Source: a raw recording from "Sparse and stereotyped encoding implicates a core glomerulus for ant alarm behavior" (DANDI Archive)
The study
The authors image the antennal lobe, the brain's first smell centre, in living clonal raider ants (Ooceraea biroi) while giving one odour, to ask how alarm pheromones and general odorants are represented across glomeruli and how alike this is between individuals.

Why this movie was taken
It is one of many recordings, from the general odorant set; paraffin oil is the negative control of the collection. A 60-day-old transgenic worker (ObirOrco-QF2, 15xQUAS-GCaMP6s, ie1-DsRed) received 48% isopropanol from 2.3 to 7.3 s. GCaMP6s in olfactory sensory neuron axons brightens as calcium rises. Right lobe; up is lateral, right is anterior, though the picture may be rotated or mirrored. Left panel: fluorescence, dim planes brightened. Right panel: largest dF/F among planes over the first two volumes, black (0% or less) to white (+185%); falls are not shown, and movement or depth drift can cause speckle, patches or bright edges. Maximum projection of 8 of 33 planes (35-140 µm deep, 15 µm apart), so depth is lost; sideways movement corrected per plane, bleaching not. 40 volumes at 0.83 per second, 0-47.18 s; 0.385 µm per pixel.

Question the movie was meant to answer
Does calcium in the antennal lobe change with isopropanol, and if so where, when and for how long?

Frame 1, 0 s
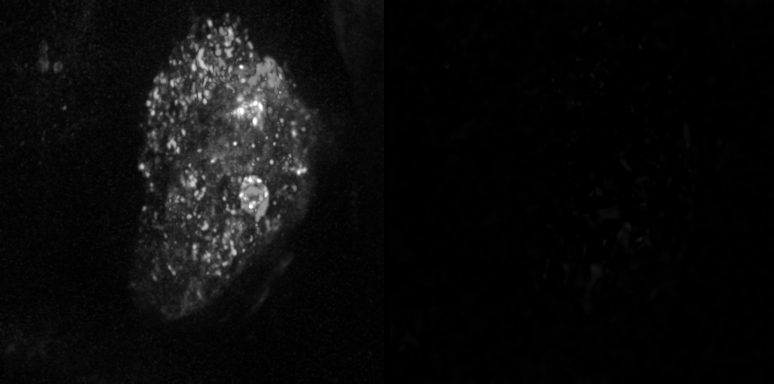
The antennal lobe is waiting in clean air, with its sensory axons at resting calcium. Olfactory sensory neurons in the antenna send axons here. In insects generally, those sharing a receptor converge on the same glomerulus, and clonal raider ants have roughly 500 glomeruli. Odour binding to a receptor-Orco channel depolarises the neuron, and spikes open calcium channels in its terminals, driving transmitter release onto projection neurons and local interneurons. Because GCaMP6s is driven through Orco, it reports this input from Orco-expressing neurons rather than the output of the lobe.

The axons fill a compact lobe with sharp margins. One rounded, strongly labelled unit in its anterior half is probably a glomerulus with dense innervation, high expression or high resting calcium; baseline brightness cannot separate these. The many bright puncta are probably axonal swellings or indicator aggregates, and stacked depths blur most glomerular borders.

The dF/F map is almost empty, with only faint scattered patches, but this volume is half of its own baseline, so near-zero values are expected and do not prove the neurons silent. Isopropanol, a small general odorant, arrives at 2.3 s. The test is whether it recruits a restricted set of glomeruli, many, or none, and how long their calcium stays raised.

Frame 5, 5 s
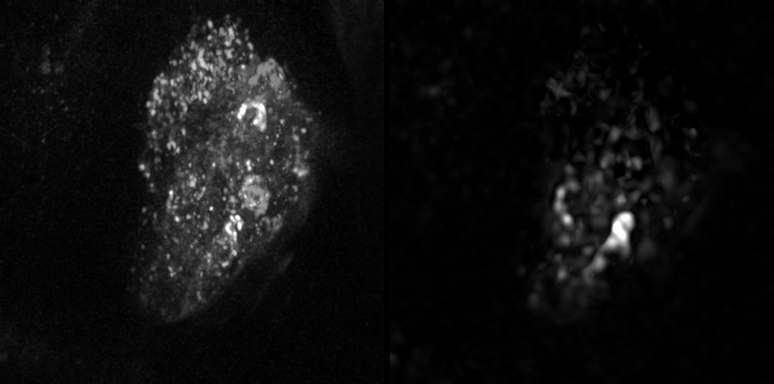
The brain has probably shifted in depth about 2.5 s into the isopropanol pulse, so most of the apparent calcium increase cannot be credited to the odour. At about 4 s, while the resting anatomy still largely held, diffuse increases of about 20% appeared in the posterior-medial and anterior-lateral lobe. Their timing suits early input to the sensory axons. However, a weaker posterior-medial increase, about 6%, was already present at 1 s, before the odour, so the first small movements could also produce them.

By 5 s an elongated patch just medial to the rounded unit reaches the top of the dF/F scale, with a weaker string of spots further posterior. Receptor-Orco currents driving spikes and calcium entry in one or a few neighbouring glomeruli could do this. Yet in the same volume a folded, labelled structure enters the resting picture exactly beneath the patch, the rounded unit loses part of its crisp outline, the bright lateral cluster becomes an arch, and many puncta rearrange. A brightly labelled glomerulus carried into the sampled planes, perhaps by muscle contraction, explains the patch and the rearrangement together; a response hidden within it remains possible.

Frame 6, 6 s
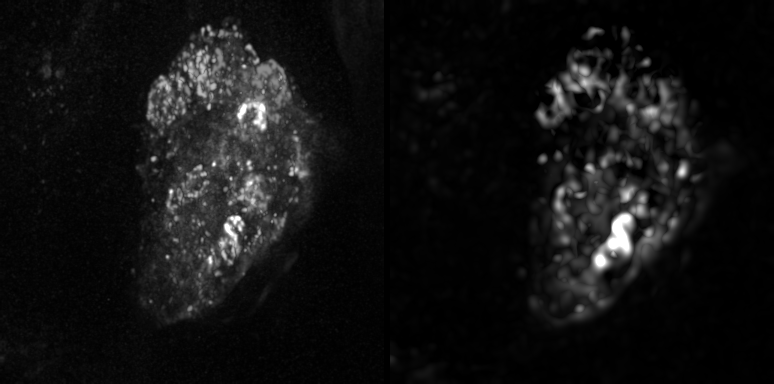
The brain has moved still further in depth about 3.7 s into the pulse, and the bright medial patch is probably mostly a labelled glomerulus exposed by that movement. The folded structure beneath the patch is now sharper in the resting picture, and the patch, still at the top of the scale, strengthens with it and extends at its posterior-medial end. Sensory axons firing under isopropanol could add to this, but a newly exposed, densely labelled glomerulus would look just as strong and steady.

The brain has not settled back, so this is more than a one-volume twitch. The rounded unit has broken up further, while rounded, glomerulus-like clusters have appeared along the lateral edge. The new lateral increases form a mesh with dark gaps, and a bright rim follows the anterior-medial border; both fit displaced axons better than widespread recruitment. The patch's behaviour after odour ends at 7.3 s should help show whether any of it is calcium.

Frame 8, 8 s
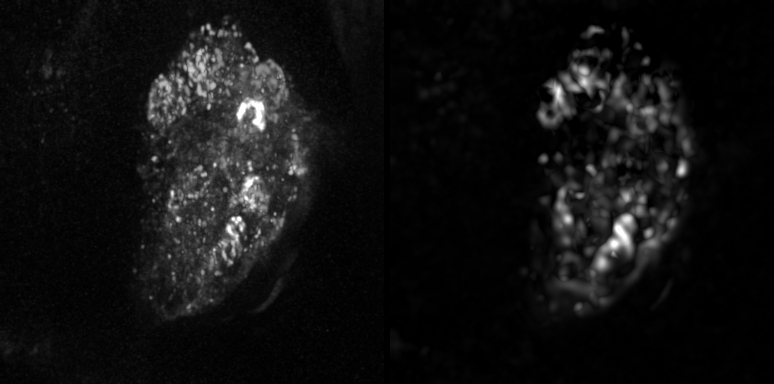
The displaced lobe has barely moved since 6 s, yet the sensory axons in the medial patch lose signal about a second after isopropanol ended. Their mean increase falls from about 98% at 7 s to 72% at 8 s, most at the posterior-medial end, leaving a narrower bright fold. When odour leaves, receptor-Orco currents should close, spiking should drop, and pumps should extrude calcium from the terminals, so some of this fall may be calcium clearing. GCaMP6s itself releases calcium slowly, so a partial fall would be expected.

The lateral clusters stay exposed and the posterior-lateral mesh, which had strengthened by 7 s, holds almost unchanged, so the brain has not returned to its starting position. The test is not clean, though: the arch and the rounded unit's remnant brighten, and a thin strand beyond the anterior-medial border sharpens. A small further depth shift could dim the patch just as well, so the fall leaves a small local response possible without establishing one.

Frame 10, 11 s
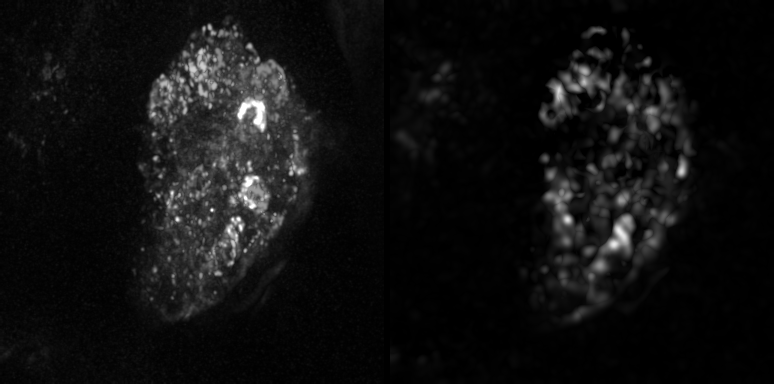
The axons of the medial patch still hold a raised signal almost 4 s after isopropanol ended, but it is not fading smoothly. The patch kept its twisted shape and stayed at about three-quarters of its peak from 8 to 10 s, then dimmed along its whole length by 11 s. Slow calcium extrusion and slow GCaMP6s unbinding could leave such a tail, yet a plateau followed by a step is not the simple decay expected once receptor-Orco currents close.

The step also coincides with tissue movement. At 11 s the rounded unit regains a ring-like outline, the strand beyond the anterior-medial border changes form, and the band along that border, stronger at 10 s, weakens. The brain has probably shifted partway back in depth, although the arch and lateral clusters remain exposed. In the same volume a compact cluster takes shape near the posterior edge, in sensory axons where the signal had been patchier since 5 s. Movement at the same moment could have uncovered it, so neither its cause nor its true start can be read here. Faint patches outside the lobe fit displacement better than late odour input.

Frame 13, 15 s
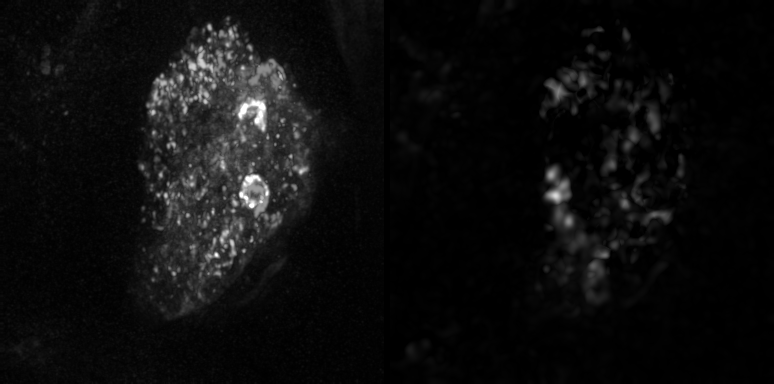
The brain probably moved partway back towards its starting depth between 13 and 15 s, and the medial patch went with it. The patch flickered from 11 to 13 s, then lost about three-quarters of its signal within one volume as the rounded unit regained a crisp ring and the folded, labelled structure just medial to it broke into puncta. That structure had lain exactly where the patch was. The patch is therefore probably mostly a brightly labelled glomerulus carried in and out of the sampled planes, since calcium clearance should not plateau for seconds and then drop so abruptly across much of the lobe. A smaller response hidden within it remains possible.

Sensory axons along the posterior edge behave differently. The compact cluster that took shape at 11 s now stands out, its core up by about 100%, with a weaker chain below it. Because displacement had blurred this site since 5 s, its calcium could have risen at any time between about 4 and 15 s, including during the odour. The arch is still exposed, so residual displacement may also explain it.

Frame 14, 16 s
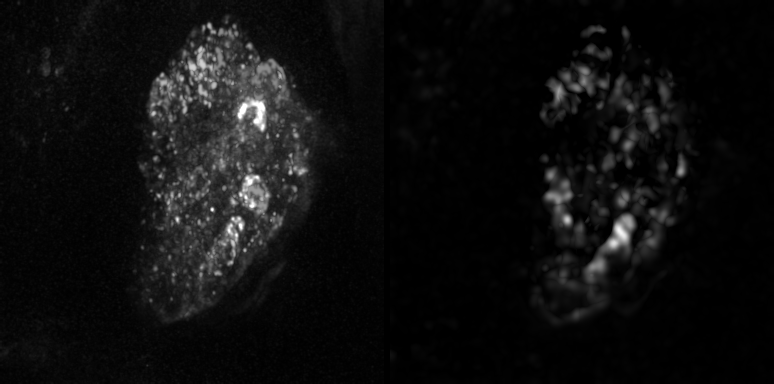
The brain has probably slipped in depth again, and the medial patch has returned with it, more than 8 s after isopropanol ended. Within one volume the rounded unit loses its crisp ring and the folded, labelled structure just medial to it reassembles, and the dF/F patch reappears along that same structure. Sensory axons could fire spontaneously, but renewed calcium entry would not by itself rearrange the resting anatomy. This second switch therefore strengthens the displacement reading: the patch mostly reports which glomerulus lies in the sampled planes. The faint outline along the medial border and the wider speckle fit the same shift.

The arch barely changes, so the displacement is probably uneven across depths, perhaps a slow muscle contraction or pulsation. The posterior-edge cluster persists through both positions, but its core loses about a third of its signal in this one. Sensory axons that lie in focus near the starting depth, with either raised calcium or a lasting local offset, would behave this way, so the swing changes how much of the cluster is seen without removing it.

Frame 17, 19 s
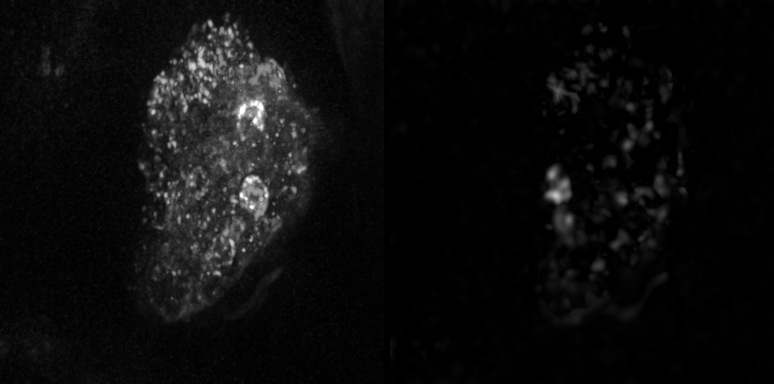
The brain probably swung back towards its starting depth between 18 and 19 s, ending the second appearance of the medial patch. The patch held near full strength at 17 s and weakened at 18 s. It disappeared by 19 s, just as the rounded unit regained its crisp ring and the folded structure beside it broke into puncta. Much of the lateral and anterior speckle faded in the same step. Sensory axons in separate glomeruli would be unlikely to clear calcium so abruptly and together, about 12 s after isopropanol ended, so this repeat supports displacement.

The posterior-edge cluster again outlasts the patch and brightens slightly at 19 s, as it did at 15 s. It seems to vary in the opposite direction to the patch, being clearest when the lobe is nearest its starting depth. Sustained or spontaneous calcium in these axons remains possible, but the arch is still exposed, so the lobe has not fully returned and residual displacement could explain the cluster.

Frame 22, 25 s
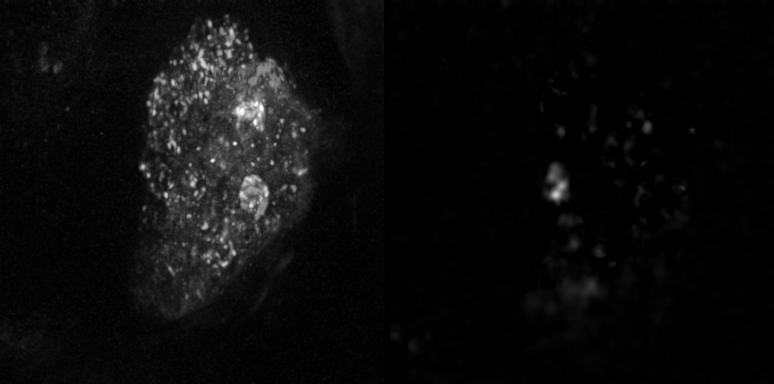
The brain is probably settling towards its starting depth, and most of the apparent calcium signal is disappearing with the displacement. From 21 to 22 s the scattered anterior and medial increases fade sharply. The rounded unit keeps its outline throughout, and by 25 s the arch has closed into a compact cluster, much as before the odour. The medial patch stays absent, as expected if it needed the displaced position.

The sensory axons in the posterior-edge cluster stay bright and fixed in place, dimming and narrowing only slightly by 25 s, while the weaker chain below them fades more. The axons immediately around the cluster have nearly regained their starting pattern, so residual displacement explains it less well than it did at 19 s. Sustained or spontaneous calcium in one glomerulus is possible, and because earlier movement hid when the cluster first brightened, a lasting odour response cannot be ruled out either. Incomplete return in one plane could also persist. A diffuse posterior-medial increase, clearest at 25 s, could be further movement.

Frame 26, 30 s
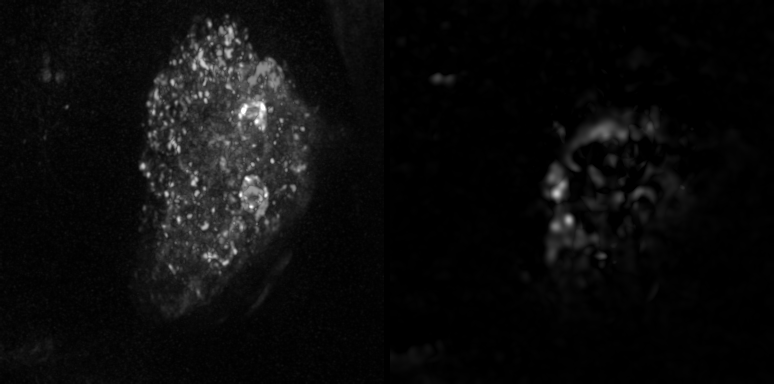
The brain probably stayed nearly still until 29 s, then shifted in depth again within one volume. Between 27 and 29 s little changed except the strand beyond the anterior-medial border, which brightened, perhaps an early sign of movement. At 30 s the compact lateral cluster opens into an arch again, while a curved dF/F band spans the lateral half of the lobe and a crescent follows the edge of the rounded unit. The crescent alone would not exclude calcium, because in honeybees the sensory axons branch mainly in the outer part of each glomerulus [PMC4148592]. But puncta outside the lobe rise in the same volume as the anatomy changes, and isopropanol ended almost 23 s earlier, so displacement explains this best.

The sensory axons in the posterior-edge cluster keep nearly the same shape and brightness throughout, so their signal does not simply follow the arch. Sustained calcium is possible, but a lasting offset in one plane would look similar. The chain medial to the cluster flickers and strengthens with the shift, making it less trustworthy. The diffuse posterior-medial increase was gone by 27 s, a brief fluctuation.

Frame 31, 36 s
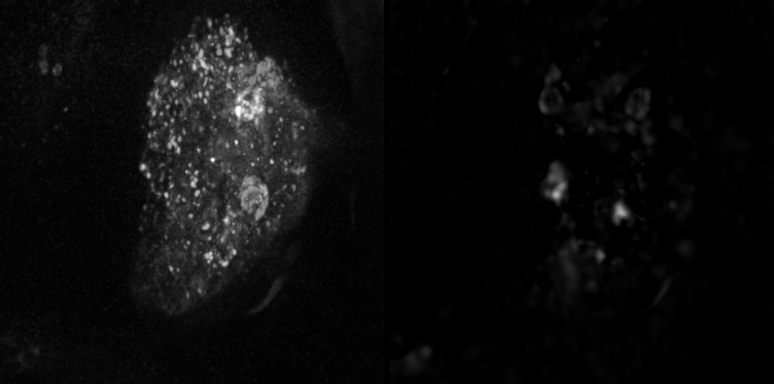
The brain probably slipped back towards its starting depth between 30 and 33 s, then settled into a slightly different position at 36 s. The lateral dF/F band vanished by 31 s, the crescent beside the rounded unit faded by 33 s, and the arch closed into a compact cluster again. A whole group of sensory axons would not shed calcium this fast while the anatomy rearranged with it, so this supports the displacement reading at 30 s.

The posterior-edge cluster barely changed through that swing and dims only slightly by 36 s, so sustained calcium in one glomerulus remains possible, as does a lasting offset in one plane. The chain medial to it fades, returns diffusely at 35 s and fades again, so it is unreliable.

At 36 s a compact spot appears within one volume just posterior-medial to the rounded unit. Brief spontaneous firing could produce it, but in the same volume the compact lateral cluster takes on a ring-like form unlike both its starting shape and the displaced arch, and tissue outside the lobe brightens. The sampled planes have therefore probably moved to a new level, and the spot is likelier to be axons brought into view. Almost 29 s after isopropanol, it is not a simple odour response.

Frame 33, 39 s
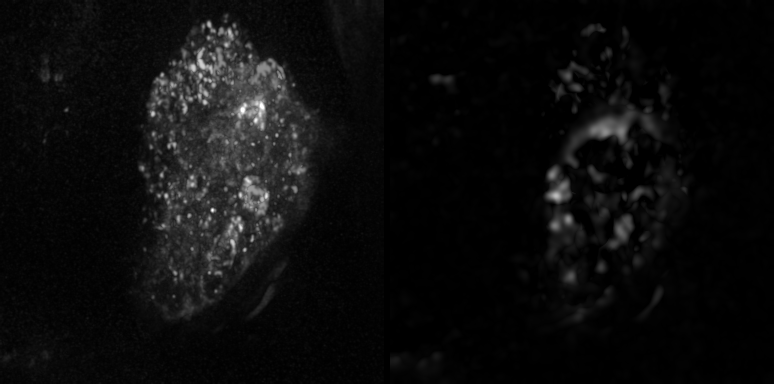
The brain probably stayed nearly still until 38 s, then slipped in depth again within one volume, giving a wider apparent calcium increase than the 30 s shift did. By 39 s the lateral cluster has opened into an arch, the rounded unit has lost its crisp ring, and the folded structure medial to it has reassembled. A curved dF/F band again spans the lateral half of the lobe. More than 31 s after isopropanol ended, this repeat of the 30 s pattern fits displacement far better than odour input.

The medial patch returns with the folded structure, though broken and dimmer than before, perhaps because the shift is only partial. The compact spot had dimmed by about a third in place by 38 s while the lateral ring faded, so brief spontaneous calcium there remains possible.

The sensory axons of the posterior-edge cluster now appear as separate spots joined by a stronger medial chain, and the core brightens by about a third with the shift. Movement therefore still changes how this cluster looks, even though it hardly did at 30 s.

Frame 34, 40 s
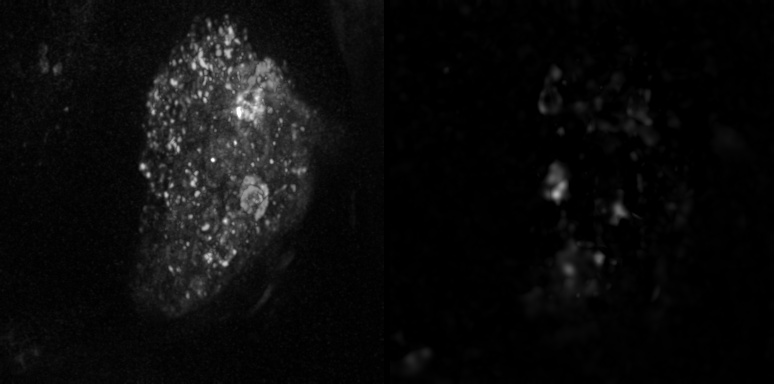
The brain probably slipped back within one volume to the position it had held at 36-38 s, taking most of the apparent calcium increase with it. The curved lateral dF/F band is gone, the rounded unit has regained its crisp ring, the lateral arch has closed into a compact, ring-like cluster, and the folded structure beside the rounded unit has broken into puncta, losing its elongated patch. GCaMP6s could hardly clear calcium signals from so many axon terminals at once in about a second, so this again supports displacement.

The sensory axons of the posterior-edge cluster keep a bright core, although their separate spots merge and the chain medial to them fades. Movement therefore reshapes this signal without abolishing it; sustained calcium or a lasting depth offset could explain the core. A compact spot again stands out just posterior-medial to the rounded unit, near its place before the shift. Its return together with the same anatomy favours axons brought back into the sampled planes, though spontaneous calcium is not excluded. A hollow posterior-lateral outline and a diffuse posterior-medial increase suggest that the lobe still sits away from its starting depth. Nearly 33 s after isopropanol, none of these increases can be tied to the odour.

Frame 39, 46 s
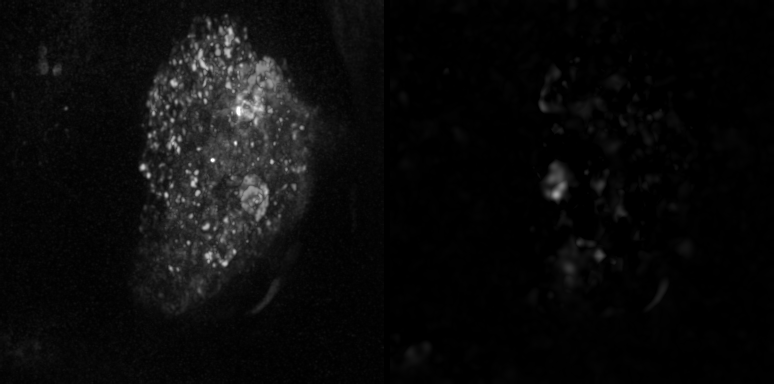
The brain probably stays near the position it took at 36 s, slightly away from its starting depth, making only small, repeated shifts. The rounded unit keeps its outline, the lateral cluster stays compact and the medial patch remains absent.

The sensory axons of the posterior-edge cluster hold nearly the same shape and brightness throughout. Sustained calcium in one glomerulus or a lasting depth offset remains possible; because movement hid when this signal began, its timing neither links it to isopropanol nor excludes it.

The compact spot posterior-medial to the rounded unit is lost by 42 s and returns weakly at 44 and 46 s, as the strand outside the lobe also strengthens. Spontaneous firing was possible there, but this shared timing favours movement. Another spot, posterior to the rounded unit, grows from 42 s and has halved by 46 s, so brief calcium or displacement could explain it.

Almost 39 s after odour offset, no isopropanol response has separated clearly from movement. Faint increases again flicker in the anterior-lateral lobe, where one appeared at 4 s, without any odour now. This weakens that early candidate, though a weak response could still be hidden.

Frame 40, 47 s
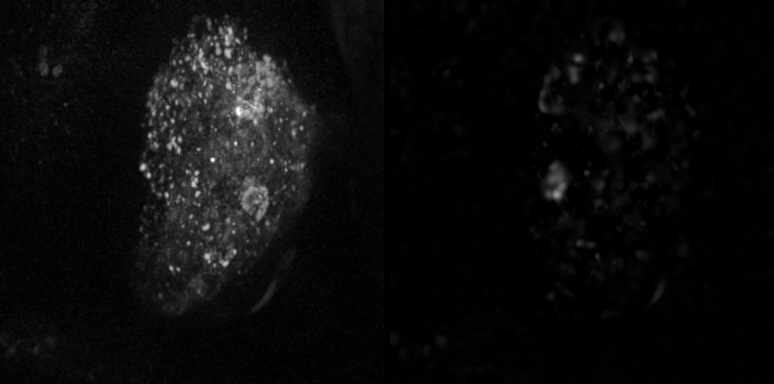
The brain probably makes one more small shift in depth as the recording ends, while the sensory axons show no new, clearly separate calcium response. Weak dF/F patches spread through the lateral half of the lobe within one volume, as the rounded unit's ring becomes dimmer and more hollow and the core of the lateral cluster changes shape. The compact spot posterior-medial to the rounded unit and the diffuse posterior-medial increase both fade in the same step, which again ties them to movement.

The axons of the posterior-edge cluster keep their shape and brightness, about 33 s after the cluster first stood out clearly at 15 s. Sustained calcium in one glomerulus or a lasting depth offset could each explain this. Its true start was hidden by movement between about 4 and 15 s, so a lasting response to isopropanol is neither shown nor excluded.

For isopropanol, the movie therefore leaves no location or duration that can be trusted. The faint 4 s increases have the right timing, but similar ones occur without odour, and a weak response may be hidden by movement.

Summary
Olfactory sensory neurons carry odour information from the antenna to glomeruli. Odour opens receptor-Orco channels, spikes follow, and calcium entering the axon terminals drives transmitter release. GCaMP6s reports that terminal calcium, so this movie follows sensory input rather than lobe output.

The axons began at rest in a nearly stable lobe. At about 4 s, during isopropanol (2.3-7.3 s), faint diffuse increases appeared while the anatomy largely held. From 5 s the brain probably shifted in depth, and a strong patch arose just medial to the rounded, bright unit. It lasted past odour offset, collapsed at 15 s, returned at 16 s and vanished by 19 s, each time with the folded, labelled structure beneath it, so displacement explains most of it.

The brain then largely settled, slipped again at 30 and 39 s, when a curved lateral band appeared, and from 36 s rested slightly away from its starting position. A posterior-edge cluster, taking shape by 11 s and clear at 15 s, persisted to 47 s.

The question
This movie does not answer the question: no isopropanol response separates from tissue movement, so no location or duration can be trusted. The 4 s increases, about 20% in the posterior-medial and 17% in the anterior-lateral lobe, have the right timing. But a weaker posterior-medial one came before the odour, anterior-lateral ones recur at 40-47 s, and a second isopropanol trial of this ant shows neither at that time. The medial patch is strong at 11 s, absent at 19 s, partly back at 39 s and absent at 47 s, following the resting anatomy rather than the odour. The posterior-edge cluster rose somewhere between 4 and 15 s, hidden by movement, so its timing decides nothing. Another ant, 55 days old, shows a broad rise from about 5 s that outlasts isopropanol to the end of its recording, so a lasting response is possible in this preparation. In published work, 48% isopropanol gave very broad responses in 2-week-old but not 2-month-old workers [PMC11265976], so little or no response in this 60-day-old ant would not be surprising. A weak or brief response could still be hidden, so this is not evidence that isopropanol is undetected.

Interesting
1. The posterior-edge cluster stays bright for at least 33 s and outlasts several swings, while the axons around it nearly regain their starting pattern by 25 s. It could be sustained or spontaneous calcium, a lasting odour response, or an offset in one plane. Confidence in calcium is low. Long odour-free recordings with a calcium-insensitive axonal marker would separate these.

2. The brain switches between similar positions within a volume or two. Muscle contraction or haemolymph pulsation could do this. It first moved clearly 2.5 s into this odour pulse, but at about 7-8 s in the same ant's other isopropanol trial and near 19 s in a propionic acid trial, so a fixed odour trigger looks unlikely. Confidence is high for movement, low for its cause. Filming the antennae and mouthparts across odour and paraffin oil trials, with muscles immobilised in some ants, would test both.

3. The rounded unit often shows a bright rim and darker core. Sensory axons may terminate mainly in its outer layer, as in honeybee glomeruli [PMC4148592]. Confidence is moderate for the rim, low for the layering, since depths are merged. High-resolution stacks with synaptic and projection-neuron labels would test it.

